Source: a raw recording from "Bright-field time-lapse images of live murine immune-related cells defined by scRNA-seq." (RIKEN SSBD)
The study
The depositors filmed single live mouse cells in bright field, then isolated each with an automated cell picker and profiled it by single-cell RNA sequencing, which gave its type. One set covers three cell lines (T cell, leukemia, hematopoietic progenitor), the other primary blood mononuclear cells (CD4+ T, CD8+ T and B cells).

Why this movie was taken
It is one of many recordings that pair a cell's label-free appearance over time with its sequencing-based type; it was not chosen for a particular event. It shows one cell assigned to the hematopoietic progenitor line, from the three-line set (imaged as a mixture, inferred from the file name). Nikon Ti2-E, 20x objective, greyscale transmitted light, one focal plane; brightness is optical contrast and depends on focus, not a reporter. 30 frames, 1 min apart, 0 to 29 min. The field is 32 x 32 µm, enlarged 4x to 0.08 µm per pixel, with fixed contrast and no averaging. The crop appears re-centred on the cell in each frame (inferred), so travel cannot be measured. No treatment, stimulus or control is recorded; medium, temperature and substrate are unknown.

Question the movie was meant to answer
What do this cell's outline, size and internal texture look like in bright field, and do they change over 29 min?

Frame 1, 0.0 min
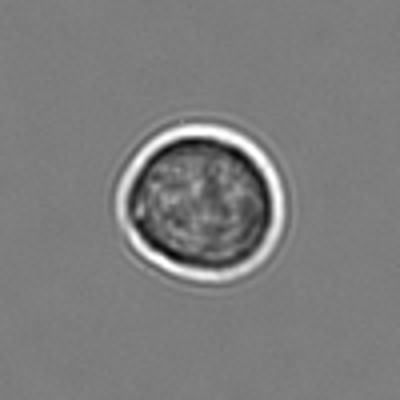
This is a single mouse hematopoietic progenitor-line cell, a blood-forming cell type that normally grows in suspension and keeps dividing. In such cells generally, a large nucleus fills much of a thin shell of cytoplasm packed with ribosomes, mitochondria and vesicles. Under the membrane, a cortex of actin and myosin pulls the surface toward a sphere, while local cortical weakening or actin polymerization can push out blebs, ruffles or a leading edge. With no label or stimulus, the recording asks how much the cell reshapes itself and rearranges its contents over half an hour, before its transcriptome gives its identity.

The cell now looks intact and mostly rounded, about 11 to 13 µm across depending on where its refractive rim is taken as the edge. The continuous, sharp boundary argues against membrane rupture, and no bleb, cleavage furrow or spread lamella is visible. The cortex is not perfectly symmetric: one side is flattened and meets a blunt corner, with a small bright spot just inside it, perhaps a slight protrusion starting or retracting, or a vesicle. The interior is finely mottled, probably from organelles and chromatin overlapping in one focal plane, so I cannot trace the nuclear envelope or assign a cell-cycle stage.

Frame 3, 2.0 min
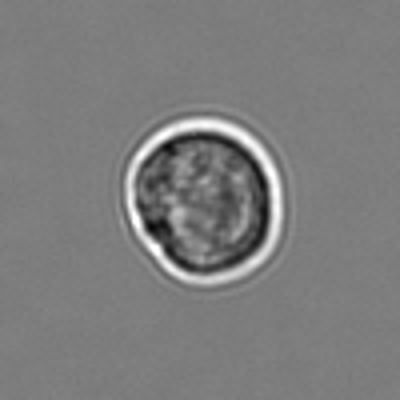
The progenitor turns slightly and reshapes its cortex on one side within two minutes, while the rest of its surface stays smooth. Over the first minute its interior pattern stays recognizable but is turned by about 20° in the image plane, so part of the shift in the flattened flank is the whole cell rotating. The blunt corner sharpens into a small step at 1 min, with a dense patch under the flattened flank beside it. By 2 min the corner is replaced by a broader, very shallow lobe with dark patches at both ends, and the flank next to it is slightly indented. This would fit a low bleb or ruffle, in which pressure or actin polymerization pushes the membrane out between stiffer cortical margins, although further turning or a tilt could also bring surface folds into the focal plane.

The cell's long axis shifts direction, but its projected area hardly changes, so there is no clear swelling or shrinkage. By 2 min the interior mottling is harder to match, and a curved band now lies opposite the lobe. It could be a nuclear margin, but without a label I cannot tell. The continuous rim still indicates an intact cell.

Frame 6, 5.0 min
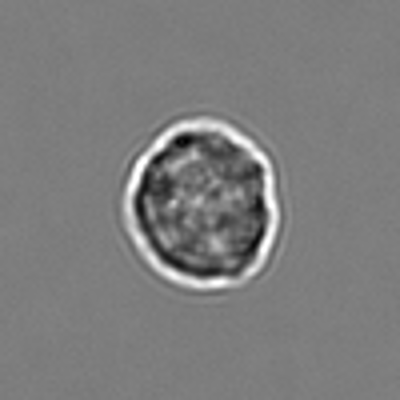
The progenitor's cortical activity has spread from one flank to most of its circumference. The low lobe is gone by 3 min, leaving a flattened flank with a faint wisp just outside it, perhaps a retracting membrane fold. That short lifetime suits a transient bleb or ruffle, although rolling could also have carried the lobe out of view. By 4 min the smooth outline has become angular, and by 5 min shallow bulges and notches lie along the side opposite the original lobe, with dense patches beneath the membrane.

Probably actomyosin tension now varies from place to place, so pressure or local actin polymerization pushes out weaker stretches between stiffer ones. The changing positions argue against one fixed leading edge. The cell's extent stays nearly constant and its rim continuous, so apoptotic shrinkage or rupture is not supported. The bright rim is thinner, which could mean slight flattening or a focus shift. The curved band seen at 2 min did not persist, weakening its reading as a nuclear margin.

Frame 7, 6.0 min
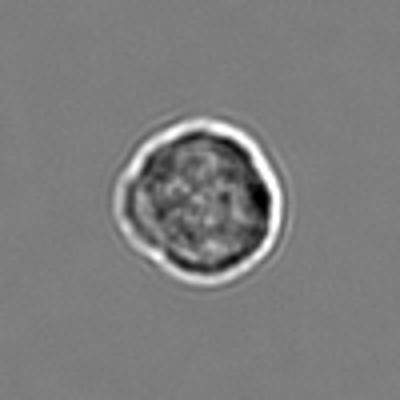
The progenitor has pushed out a new broad, low lobe within a minute, on a flank that was smooth at 5 min, while the notched opposite side has rounded out. Sharp shoulders bound the lobe, which spans roughly 7 µm but rises only about 1 µm, and its rim is fainter than elsewhere, as expected if this part is thinner. The cell is now almost as wide as it is long.

This resembles the 2 min lobe and strengthens the idea of repeated, short-lived protrusions at changing sites. Probably the cortex weakened or detached between two stiffer margins and pressure pushed cytoplasm outward, although a broad actin-driven ruffle would look similar. The pale band inside the lobe could be organelle-poor cytoplasm, but a similar band lay there before, so it may be optical fringing.

A dense patch now sits beneath the opposite membrane, perhaps a fold or clustered organelles. Rolling could explain some of the rearrangement, and the rim remains continuous.

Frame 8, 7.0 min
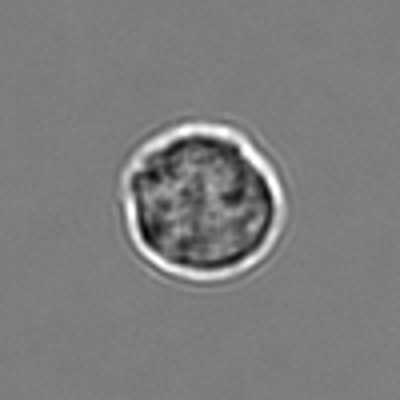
The progenitor has taken back most of the 6 min lobe within a minute. The flank it occupied is now a smooth, bright-rimmed curve, with only a blunt corner and a dense patch left near one former shoulder. Such quick withdrawal is what a bleb would do as actin and myosin reassemble under its membrane and pull it in, though a collapsing ruffle or rolling could look the same.

On the opposite side, a small step now interrupts the cortex, and the rim beyond it is fainter over a gently rounded stretch. This may be the next low protrusion starting. The dense patch that lay against that membrane is gone, and a comma-shaped one sits about 2 to 3 µm inside. It could be the same material moved inward, or a different fold or organelle cluster in focus.

The cell's outline is slightly smaller, about 12.5 µm across, which losing the lobe partly explains. The rim stays continuous, so this is not evidence of apoptotic shrinkage.

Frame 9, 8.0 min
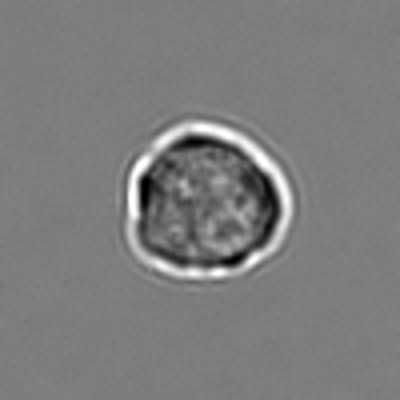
The progenitor has switched from withdrawing one lobe to bulging gently at several sites at once, so its nearly round outline is now a blunt polygon. The step seen at 7 min has smoothed into a straight flank, and the membrane beyond it now bows out to a rounded corner that ends in a shallow notch. This partly supports the earlier suggestion that a low protrusion was starting there. Another slight bulge with a fainter rim has formed on the opposite flank, where the edge was smooth a minute ago. Probably actomyosin is holding the straighter stretches taut while weaker cortex between them yields to pressure or actin growth.

The comma-shaped patch is gone and the interior mottling looks finer, with the darkest patches now just beneath the membrane. That fast turnover makes a stable organelle cluster less likely than a fold, rolling or a focus change. The cell is slightly wider but no taller, and its rim is unbroken, so nothing here indicates division or death.

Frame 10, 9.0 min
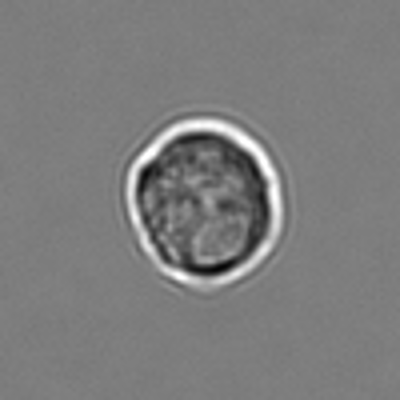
The progenitor has pulled in the gentle bulges seen at 8 min and shifted its long axis by roughly a right angle. It is about 0.8 µm narrower and about as much longer, so this is mainly a change of shape or orientation, with no clear loss of volume. The rounded corner and its notch have smoothed away, and the bulge on the opposite flank is now a straight, slightly indented edge. One blunt shoulder remains. Probably actomyosin tightened over the bulging stretches and the displaced cytoplasm filled out the rounded end, though a roll could also turn the axis.

Inside, a smooth, rounded area about 4 µm across with a thin bright border now lies near that end; a vaguer ring was there at 8 min. It could be part of the nucleus, a large vacuole, or a low bleb seen face-on. Whether it persists will help separate these. The granular cytoplasm beside it and the unbroken rim still suggest an intact cell.

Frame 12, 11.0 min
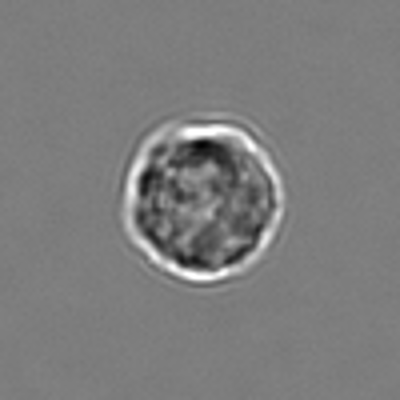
The progenitor has rounded up and is now bulging gently on both sides of a taut-looking stretch of cortex. At 10 min it was still elongated, but the old shoulder had smoothed away and the opposite flank was slightly indented around a blunt corner. By 11 min it is about 1 µm shorter and hardly wider, its projected area is about 6% smaller, and low, faint-rimmed bulges flank a straighter, brighter edge. Probably the cortex is contracted in that stretch while weaker membrane beside it yields to pressure or actin growth, as in earlier lobes. The straightness is better evidence than the brightness, because the rim on that side has been brighter in most frames so far, whatever the cell's shape.

A dense arc runs from beneath the straight edge into the cell, just inside one bulge. In blebbing cells the old cortex can briefly remain at the base of a bleb, which would look like this, but a membrane fold or nuclear margin would too.

The smooth rounded area seen at 9 min was gone by 10 min. That weakens the stable vacuole reading, though rolling or a focus shift could have hidden one. The rim remains unbroken.

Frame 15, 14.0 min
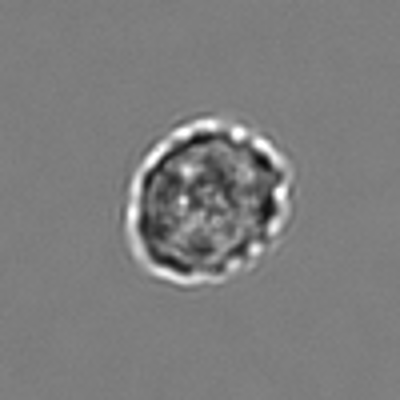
The progenitor has moved from a few broad bulges to fine, repeated folding along roughly half its cortex, around one protruding site that stays raised throughout. At 12 min its outline is angular, and one corner ends in a notch with a dense arc just inside. By 13 min a small bud, about 2.5 µm wide and 1 µm high, stands there, with a low bump on a neighbouring flank. At 14 min the rounded bud has become a pointed corner beside a notch, within about 25° of the same place and still about 0.5 µm proud of the outline, and the edge around it is beaded with bright spots about 2 to 3 µm apart.

The site therefore stays active for at least two minutes. That suits a small bleb, since in other cells blebs expand over 10 to 30 s and retract over 1 to 2 min (PMC4632591), although a ruffle or fold could last as long. Dense material lies just inside it in all three frames; it could be old cortex at a bleb base or a fold. The beads are probably membrane folds, short ruffles or tiny blebs, perhaps slack membrane gathered as the cortex contracts. A focus change may exaggerate them, since the interior is also crisper.

Although the rim now varies in brightness, the boundary remains traceable and the cell has not shrunk, so the beading alone does not indicate apoptosis.

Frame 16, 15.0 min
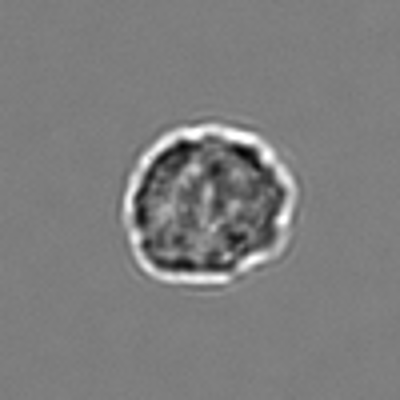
The progenitor has lost most of its fine surface folding within a minute and returned to broader cortical shapes. The beads seen along half its edge at 14 min have given way to an almost continuous, thicker bright rim, with only a couple of bright spots left. Such quick recovery fits small folds or blebs being smoothed as the cortex re-tensions, and weighs against progressive apoptotic blebbing. The whole rim thickened, however, so a focus shift probably accounts for some of the difference.

Where the beads were densest, the membrane now steps inward by about 1 µm at the end of a straight flank, and beside the step a low, faint-rimmed bulge has formed. Probably a taut or folded stretch of cortex separates two weaker ones, as in earlier lobes. A dense patch and bright spot just inside the step could be folded membrane or vesicles.

The cell is about 0.7 µm shorter and 0.5 µm wider, which suggests reshaping or rolling without clear volume loss. One shallow indentation is not evidence of a cleavage furrow.

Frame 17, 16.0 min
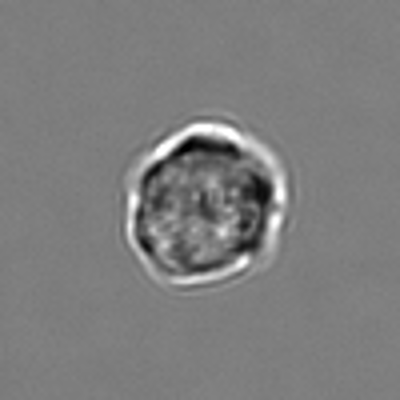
The progenitor has pulled in the side that bulged at 15 min, and its inward step has softened into an overlap instead of deepening. The straight flank is now a gentle curve, but its bright edge still ends where the step was, just inside a fainter outer margin. This is probably an overlapping fold or the remnant of the low lobe. Lying on one side only and not cutting further in, it does not look like an early cleavage furrow. The cell is about 1 µm narrower and only slightly taller, and its projected area is about 7% smaller. Retracted bulges, rolling or cytoplasm moving out of the focal plane could account for that, so it does not establish shrinkage.

Elsewhere the cortex is angular again, with a blunt, bright-rimmed bulge backed by a dense band. Probably contraction smooths one stretch while pressure or actin growth bows out another.

A small ring, roughly 2 µm across, lies near one flank beneath a dense patch. It could be a vesicle or a fold; its persistence would help decide.

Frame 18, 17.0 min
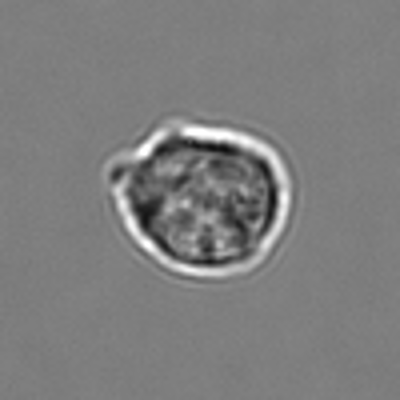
The progenitor has concentrated its surface activity at one end, drawing that side into a blunt taper tipped by a small bud while most of the remaining cortex rounds smooth. The bud is roughly 2 µm wide and projects about 1 µm, with a dense centre and a fainter outer edge. It could be a small bleb at a weak spot, a ruffle seen edge-on, or a membrane fold gathered by contraction. The cell is nearly 2 µm longer along this axis, bud included, and about 1 µm shorter across it, which fits reshaping or rolling better than swelling.

Next to the bud the cortex is straight and bright up to a second corner, where the rim fades, and a dense patch lies under the other flank. One end looking different hints at brief polarity, but one frame cannot show whether it is a front or a rear.

The overlapping edge seen at 16 min has become a single smooth rim, which favours a fold or low-lobe remnant that resolved. The small ring is no longer recognizable, weakening the stable-vesicle reading.

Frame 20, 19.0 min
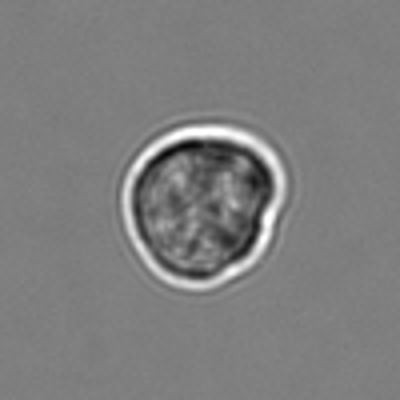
The progenitor has withdrawn its tapered end and moved its surface activity to the opposite flank, becoming rounder overall. The bud and its neighbouring corner are gone by 18 min, leaving smooth cortex. That brief life again suits a bleb or fold pulled in by actomyosin, and it weakens the hint of polarity at 17 min, although rolling could also have carried the bud out of view.

At 18 min the opposite flank bulges slightly, with a faint rim and dense patches beneath. By 19 min that flank is drawn inward, with two shallow notches about 5 µm apart and a low bump between them. Probably the bulge retracted as its cortex rebuilt, gathering membrane into folds where tension is uneven. Both notches lie on one side, so they do not suggest a cleavage furrow.

The cell is shorter along its former long axis but wider across it, without clear volume loss. A focus shift may explain the thicker rim and softer interior texture, so loss of the dense patches need not mean organelle movement.

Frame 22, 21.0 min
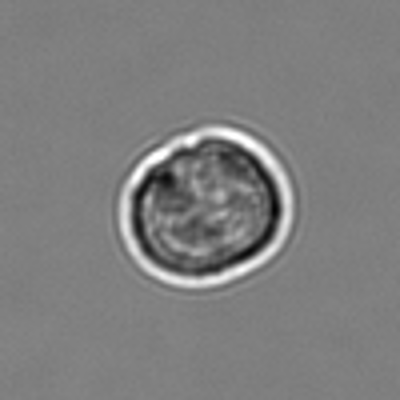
The progenitor has smoothed its whole cortex and then folded it again on a different side, all within two minutes. By 20 min both notches are gone and the cell is nearly circular, as expected when actomyosin tension evens out around the surface. By 21 min the flank opposite the old notches is flattened, with a sharp notch and bright beads along about 5 µm of edge. Probably this stretch contracted and gathered slack membrane into folds, although a half-turn roll could have brought the earlier folds here. The rounding's brevity argues against mitotic rounding, which usually lasts many minutes.

A dense patch about 1.5 µm wide sits just beneath the flattened flank. It could be the base of a fold or clustered organelles, perhaps related to a patch lying deeper at 20 min. A pale arc parallels the opposite cortex, either a nuclear margin or optical fringing. The cell is about 1 µm wider and 0.5 µm shorter than at 20 min, with a continuous rim, so it has reshaped or rolled without clear swelling.

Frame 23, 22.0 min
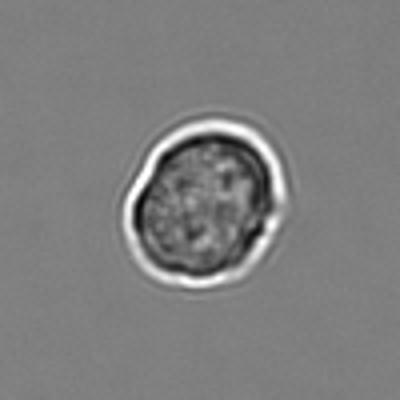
The progenitor has smoothed the beaded flank within a minute, moved its sharpest cortical fold to the opposite side and stretched into a clearer oval. Only a shallow dip remains near the old beads, as expected if slack membrane is taken up when actomyosin tension evens out, though rolling could also have carried the folds away.

On the opposite side the membrane now makes a small step where the rim fades over about 1 µm, beside a straight flank backed by a dense patch. Probably a contracted stretch meets a weaker, bulging one, or two folds overlap. With no visible spill of contents, the faint spot does not indicate rupture. The dip and step lie roughly opposite each other, but both are shallow and unlike, so they are weak evidence for a cleavage furrow unless they deepen together.

A second dense arc follows the membrane above the step, perhaps displaced cortex, a nuclear margin or fringing. Measured along the bright rim, the cell is now about 13.3 µm long and 11 µm across, one of its most elongated shapes so far, while its area is nearly unchanged. That fits reshaping or rolling, not a change in volume.

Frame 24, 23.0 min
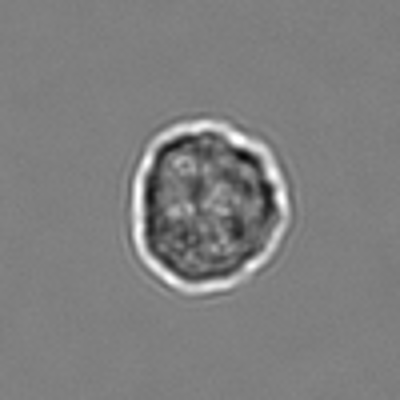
The progenitor has closed the cortical step seen at 22 min and shifted its folding to the neighbouring flank, which was a smooth arc a minute ago. The faint spot in the rim is now a continuous edge ending in a blunt corner, which supports a passing fold or overlap and further argues against rupture. The shallow dip has also smoothed away instead of deepening with the step, so the weak case for a cleavage furrow falls.

On the newly angular flank, a shallow notch and a second bend each have a dense patch, about 1.5 to 2.5 µm long, just beneath the membrane. Probably actomyosin is pulling locally there while membrane between the taut points bows out, though rolling could have brought these folds into view.

A small ring, about 2 µm across, lies under the opposite shoulder. It may be a vesicle, but the earlier ring did not last. The thinner rim and crisper granules suggest a slight focus shift. The cell is about 0.5 µm taller and slightly narrower, without clear volume change.

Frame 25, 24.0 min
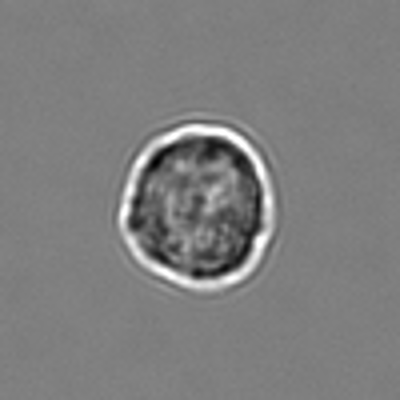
The progenitor has smoothed the flank that was notched at 23 min and moved its sharpest bend to the opposite side. The notch, the second bend and the patches beneath them have given way to an even arc, as expected if cortical tension evened out and the slack membrane was taken up. The blunt corner beside them has mostly drawn in, leaving a small inward step where the rim fades over about 2 µm, perhaps a fold or the remnant of a retracting bulge.

Across the cell, a straight flank now bows out to a blunt corner with a dense patch about 1.5 µm wide just inside. Probably weaker cortex is yielding there to pressure or actin growth, although rolling could have swapped the two sides. An outward corner facing an inward step does not make a cleavage furrow.

The cell is about 0.5 µm shorter and hardly narrower, so shrinkage is not established. The small ring is no longer recognizable, which weakens the vesicle reading, but the thicker rim and softer granules suggest a focus shift that could hide it.

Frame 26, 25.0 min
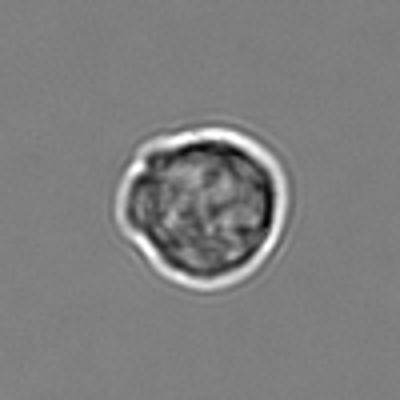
The progenitor has pushed out a broad lobe on the flank that ended in a blunt corner at 24 min, while the opposite cortex has smoothed into an even arc. The lobe spans about 6 µm and rises about 1.5 µm above a line joining its two shoulders, roughly 0.8 µm more than a round outline would, and its rim is fainter than the rim beside it. A smaller, faint-rimmed bulge lies just beyond the sharper notch. This supports the earlier suggestion that weak cortex was yielding at that corner, although rolling could have brought the lobe into view.

A faint dense line crosses the lobe's base, roughly continuing the curve of the cell body. It could be old cortex left behind as membrane detached, which would favour a bleb over an actin-driven ruffle, but a fold or optical fringing could look similar.

The cell is about 1.2 µm wider, largely where the lobe protrudes, and slightly shorter, so swelling is not established. The shoulders frame a small cap well off the cell's middle, unlike a cleavage furrow. The inward step seen at 24 min is gone, consistent with a passing fold.

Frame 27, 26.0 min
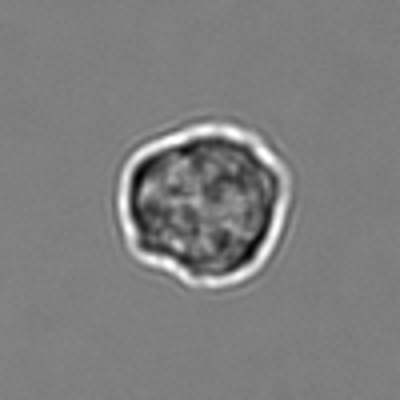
The progenitor has taken back the lobe it pushed out at 25 min and moved its cortical bending to two other flanks. Both shoulders and the faint-rimmed bulge beside them have merged into a smooth, evenly bright curve, and the dense line across the lobe's base is gone. That suits a bleb whose new cortex contracted and drew it in, although a collapsing ruffle or rolling could look the same.

Next to the former lobe, the membrane now dips gently between two blunt corners about 4 to 5 µm apart, with dense material beneath. Across the cell, a short, bright, flattened stretch leads to a low corner with a fainter rim and a thin dense line just inside. Probably taut cortex there borders a weaker patch that is starting to yield.

The dip and flattened stretch lie roughly opposite, but both are shallow, and a similar pair at 22 min smoothed away, so a cleavage furrow is not supported unless they deepen. Overall extent is almost unchanged, which indicates reshaping without clear volume change.

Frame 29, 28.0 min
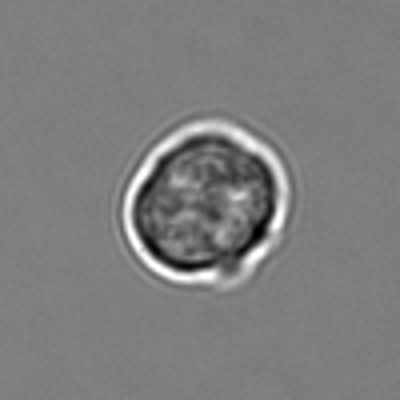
The progenitor has smoothed both flanks that were bent at 26 min and narrowed its surface activity to one new site, where it has pushed out a small bud. By 27 min the dip is gone and the outline is many-sided, with dense beads along one flank and a faint break in the rim beside a bright spot. By 28 min a bud about 2 to 2.5 µm wide, rising less than 1 µm, stands near that break, with a faint rim and dense material at its base. Most other cortex is smooth, so the opposed dip and flattened stretch were not a cleavage furrow.

Next to the bud, a straight, bright stretch about 5 µm long ends in another faint step over dense material. Probably this stretch is contracted and cytoplasm bulges through weaker cortex at its end, although a fold or ruffle seen edge-on could look similar, and rolling may contribute. A dense patch lay just inside this region at 26 and 27 min, perhaps the same material.

The cell is slightly narrower and taller, without visible spill or clear volume loss.

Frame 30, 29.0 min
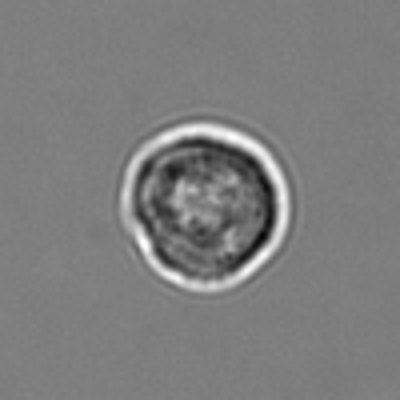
The progenitor has withdrawn the small bud within a minute and returned to a nearly circular outline, with one new irregularity about a quarter of the way round from the bud. The straight stretch beside the bud is now a smooth, continuous edge, and the dense material at the bud's base is gone. This again suits a small bleb drawn in by actomyosin, although a collapsing ruffle or rolling could look the same.

At the new site the membrane steps inward by less than 1 µm beside a short bright stretch. Beyond the step, a broad flank bows out slightly with a fainter rim, probably weaker cortex yielding next to a taut patch. A pale arc inside it could be a nuclear margin, a bleb base or fringing.

Across 29 min the cell repeatedly reshaped its surface at shifting sites, without lasting polarity, a cleavage furrow or rupture. Its projected area did not fall; it averaged about 4% more over the last six frames than over the first six, which could be slight flattening or focus. That supports a live, cortically active cell, but not which molecules drove it.

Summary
A progenitor's outline reflects a contest between its actomyosin cortex, which pulls the surface toward a sphere, and internal pressure or actin growth, which pushes weaker stretches outward. This unlabelled movie shows the shapes but not the forces, so that mechanism is inferred. The cell began mostly rounded with one flattened flank and turned by about 20° in the first minute. It then formed broad, low lobes that largely disappeared within about a minute (2, 6 and 25 min) and small buds (13, 17 and 28 min). The 13 min bud arose at a site that stayed raised from 12 to 14 min; the others were seen in one frame each. Between these, its outline became a blunt polygon (8 and 16 min), its edge beaded with fine folds (14 and 21 min), and its surface smoothed again (18, 20 and 29 min). Active sites kept shifting, without a lasting front or rear. Notches and steps resolved instead of deepening, so no cleavage furrow formed, and neither rupture nor progressive shrinkage appeared. Rolling or focus shifts could explain some of the changes, and frames a minute apart can miss whole protrusions.

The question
The movie answers this partly. It is clear on outline: the cell is rounded but repeatedly reshapes, from mostly smooth (0 min) to a blunt polygon (8 and 16 min), notched (23 min), lobed (25 min) and nearly circular (20 and 29 min). Size is fairly clear: the outer bright rim spans roughly 12 to 14 µm, apart from the bud at 17 min, and the area inside the rim's crest stays between about 111 and 124 µm². It averages about 4% more in the last six frames than in the first six, which could be flattening or focus; one plane cannot give volume. Texture is least clear: the interior stays finely mottled, but most neighbouring frames cannot be matched even after allowing for turning, and no nucleus can be traced. Two of three other progenitor recordings show knob-like projections, in one for nearly the whole half hour, while the third is mostly rounded. A leukemia cell has a long tail, and a T cell is rounded too. So roundness alone does not mark a progenitor, and these few cells cannot define each line.

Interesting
1. Some lobes look like blebs: the 25 min lobe had a faint rim and a dense line across its base, and was gone at 26 min. In other cells blebs expand over 10 to 30 s and retract over 1 to 2 min (PMC4632591), so a bleb would appear in only one to three frames here. I am moderately confident in a bleb-like process, less so in the line; faint rims are weaker evidence, because one side of the rim is brighter in almost every frame. Imaging membrane and F-actin every few seconds, with and without myosin inhibition, would separate blebs from ruffles.

2. Fine beading appeared and vanished within about a minute (14 to 15 and 21 to 22 min). The cell may gather slack membrane into folds and release it as tension changes, but the interior was also sharpest at 14 min, so focus contributes and confidence is low to moderate. Fast z-stacks with a membrane dye, plus tether-pulling tension measurements, would test this.

3. Protrusion sites kept moving without lasting polarity, unlike the progenitor that held a knob at one end. This cell may not be polarized, or rolling may scramble positions; confidence in the cause is low. Tracking a nuclear label and surface beads would measure rotation, and adding a chemokine or adhesive substrate would test whether activity settles at one end.

